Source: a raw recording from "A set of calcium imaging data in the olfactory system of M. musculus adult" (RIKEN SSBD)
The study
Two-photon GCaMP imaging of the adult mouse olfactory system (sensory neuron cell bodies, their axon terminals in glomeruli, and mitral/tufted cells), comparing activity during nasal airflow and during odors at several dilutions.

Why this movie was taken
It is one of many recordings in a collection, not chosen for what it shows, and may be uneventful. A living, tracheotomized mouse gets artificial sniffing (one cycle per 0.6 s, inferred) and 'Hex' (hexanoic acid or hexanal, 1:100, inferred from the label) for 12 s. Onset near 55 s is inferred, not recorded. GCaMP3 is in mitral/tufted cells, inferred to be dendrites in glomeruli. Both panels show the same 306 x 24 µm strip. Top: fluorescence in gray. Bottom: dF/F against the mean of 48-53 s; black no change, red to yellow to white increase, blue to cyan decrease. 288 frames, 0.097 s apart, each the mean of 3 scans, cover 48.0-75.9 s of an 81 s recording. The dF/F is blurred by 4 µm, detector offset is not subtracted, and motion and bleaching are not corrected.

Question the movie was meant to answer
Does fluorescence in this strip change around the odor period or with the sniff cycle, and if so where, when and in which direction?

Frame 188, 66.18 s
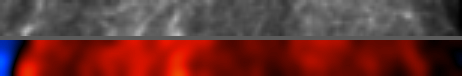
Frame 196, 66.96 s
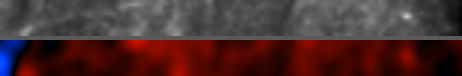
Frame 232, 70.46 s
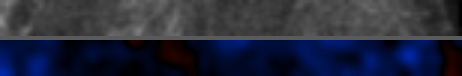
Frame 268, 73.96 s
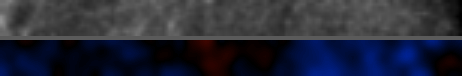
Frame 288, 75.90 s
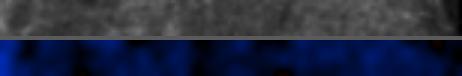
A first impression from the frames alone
After odor, one territory falls below rest and nearly stops following airflow for about 7 s while its neighbor keeps most of its rhythm. Seen: once the pulse due near 67.1 s fails to appear, the first territory settles about 14-15% below baseline. Its sniff rhythm drops from about 5% to under 1% either side of the mean, then returns toward 4% after about 74 s. The bright-end territory returns to baseline and keeps about two-thirds of its rhythm. Known: prolonged odor can weaken responses at the sensory neurons, and airflow can drive some of them. Inference: sensory neurons shared by odor and airflow stay adapted in this glomerulus, or local inhibition outlasts the odor. The level below rest suggests that ongoing airflow drive normally holds resting calcium up.

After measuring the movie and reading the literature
One glomerulus briefly ignores airflow after odor ends
After a 12-second odor ended, one patch of a mouse's olfactory bulb fell about 14-17% below its resting calcium level and kept only 11-21% of its sniff rhythm over the next few seconds in all four trials examined (one odor, one strip), while a patch at the strip's edge kept 89-105% and the other patches lost varying amounts.

Mitral and tufted cell dendrites in a glomerulus can follow each artificial sniff without odor. Here several neighbouring regions, read as separate glomeruli, show that rhythm at 1.66-1.67 Hz. What happens to it after a 12 s odor? The tests that would settle the cause (blank air, sensory-terminal imaging, pausing airflow, blocking inhibition) could not be run, so mechanism below is inference.

In the territory that responds first, ripple before odor is 5.3% of resting fluorescence. At 68.0-69.2 s it is 0.0% and the level is 15% below rest. Ripple stays below half of its resting size until about 73.4 s. All four trials agree: over 68-72 s this territory keeps 11-21% of its rhythm and lies 13.7-17.2% below rest. Both halves of the territory show it, so it is not one bright spot. The contrast with neighbours is graded: the bright-end territory keeps 46-84%, and the middle one 38-96%.

Airflow had not stopped. A glomerulus at the strip's edge, quieted during odor, has its rhythm back by 68.0-69.2 s and keeps 89-105% over 68-72 s. Frame averaging lowers this rhythm by only 4%. Lateral motion and bleaching do not explain the loss; trial 18 alone may include a focus change.

Why fall below rest? Calcium signals here decay with a constant near 0.6 s, which blurs sniff pulses. In a linear indicator, losing this ripple implies losing at least 12-15% of standing fluorescence, and the observed fall meets that in four of four trials. That fits airflow normally holding resting calcium up. But the rule fails in the bright territory in four of four trials, where ripple shrinks with too little fall in level, and level and ripple recover together clearly in only two trials. The idea is compatible with the data, not established. Reduced indicator sensitivity at low calcium could also exaggerate the loss.

The site is open. Columns whose response declined more during odor fall further below rest, as sensory adaptation would give; yet the glomerulus still pulsed at 15-16% late in the odor. Local inhibition or after-hyperpolarization fits published post-odor suppression of mitral/tufted glomeruli, whose authors find sensory adaptation alone insufficient. Another study assigns slower habituation to the periphery.

That post-odor suppression is the nearest known result. What remains is its sniff-by-sniff form under continuing airflow, not found in the passages read. The likely source paper could not be opened and may plot these traces. The evidence is one glomerulus, one odor and probably one animal.

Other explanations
1. Sensory-neuron adaptation shared by odor and airflow (about 40%). For: territory-specific; columns that decline more during odor fall further below rest in 4 of 4 trials (r -0.51 to -0.76); published glomerular habituation is assigned to the periphery. Against: the glomerulus still pulses at 15-16% late in odor; the published habituation lasts minutes; total odor response does not predict loss (r -0.16 to 0.25 for amplitude ratio).
2. Local inhibition or after-hyperpolarization of mitral/tufted cells (about 40%). For: mitral/tufted glomeruli excited by odor are reported suppressed at offset, with sensory adaptation alone held insufficient. Against, weakly: the edge glomerulus, quieted during odor, has its rhythm back by 68.0-69.2 s, so lasting inhibition cannot be bulb-wide; local inhibition is untouched by this.
3. Indicator floor: low GCaMP3 sensitivity at low calcium may exaggerate rhythm loss (about 25% as a contributor, not exclusive); untested, and it still needs a calcium fall.
4. Focus, motion, bleaching (under 5% overall): structure is normal in 3 of 4 trials, and baseline brightness persists across trials (264, 249, 273, 268). Trial 18 is less clean.
5. Changed airflow at valve closure (under 5% as sole cause): edge keeps 89-105%. Residual odor vapor is not excluded.

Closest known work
Nearest opened: PMC13066794 (passages): mouse mitral/tufted glomerular dendrites, GCaMP6f; glomeruli excited by odor are suppressed after offset and the inverted pattern persists. Same: suppression of odor-excited mitral/tufted glomeruli for seconds. Differs, and what is left as new here: the sniff-by-sniff rhythm is nearly lost in that glomerulus under continuing artificial airflow. The passages read do not report this.
PMC4585128 (opened, passages): 30 s odor reduces later glomerular odor responses for minutes, attributed to sensory neurons. Differs: tests odor responses, not airflow rhythm; slower.
PMC8474650 (opened, passages): compares input and output adaptation and says the bulb contributes; no undershoot or airflow passage found by the search terms.
PMC7378796 (opened, passages): baseline sniff-locking in sensory neurons and mitral/tufted cells; passages read do not describe its loss after odor.
PMC3578271 (opened, passages): odor-inhibited glomerular neuropil, thought postsynaptic; not this after-effect.
PMC4672005 (abstract only): mitral/tufted responses change with odor adaptation.

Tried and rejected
Phase slip and display gamma rejected. Frame averaging rejected: 4% attenuation, equal at all times; a local spot rejected: halves and row bands of the territory agree. Lateral motion 0.35 enlarged px or less; focus unlikely except possibly trial 18. The dF/F panel's blur and baseline were not used; measurements came from the gray panel, which is lightly smoothed.
Against the reading: bright-territory level fails the ripple prediction in 4 of 4, mid in 2 of 4; mid loses over half its rhythm in 2 of 4 and bright in 1 of 4, so the effect is not exclusive to one territory. Mid's rhythm is irregular before odor (windows 0.9-12.3%), so it is a poor comparison. Total odor response does not predict loss; level-rhythm correlation is weak in 2 of 4.
My earlier draft called the 7 s figure wrong; a check shows below half for about 6 s in this trial, so that was softened. Two scripts failed partly or wholly and were rerun. Two literature searches were refused for quota. The printed output of a check was cut in its last line (right half of trial 20).

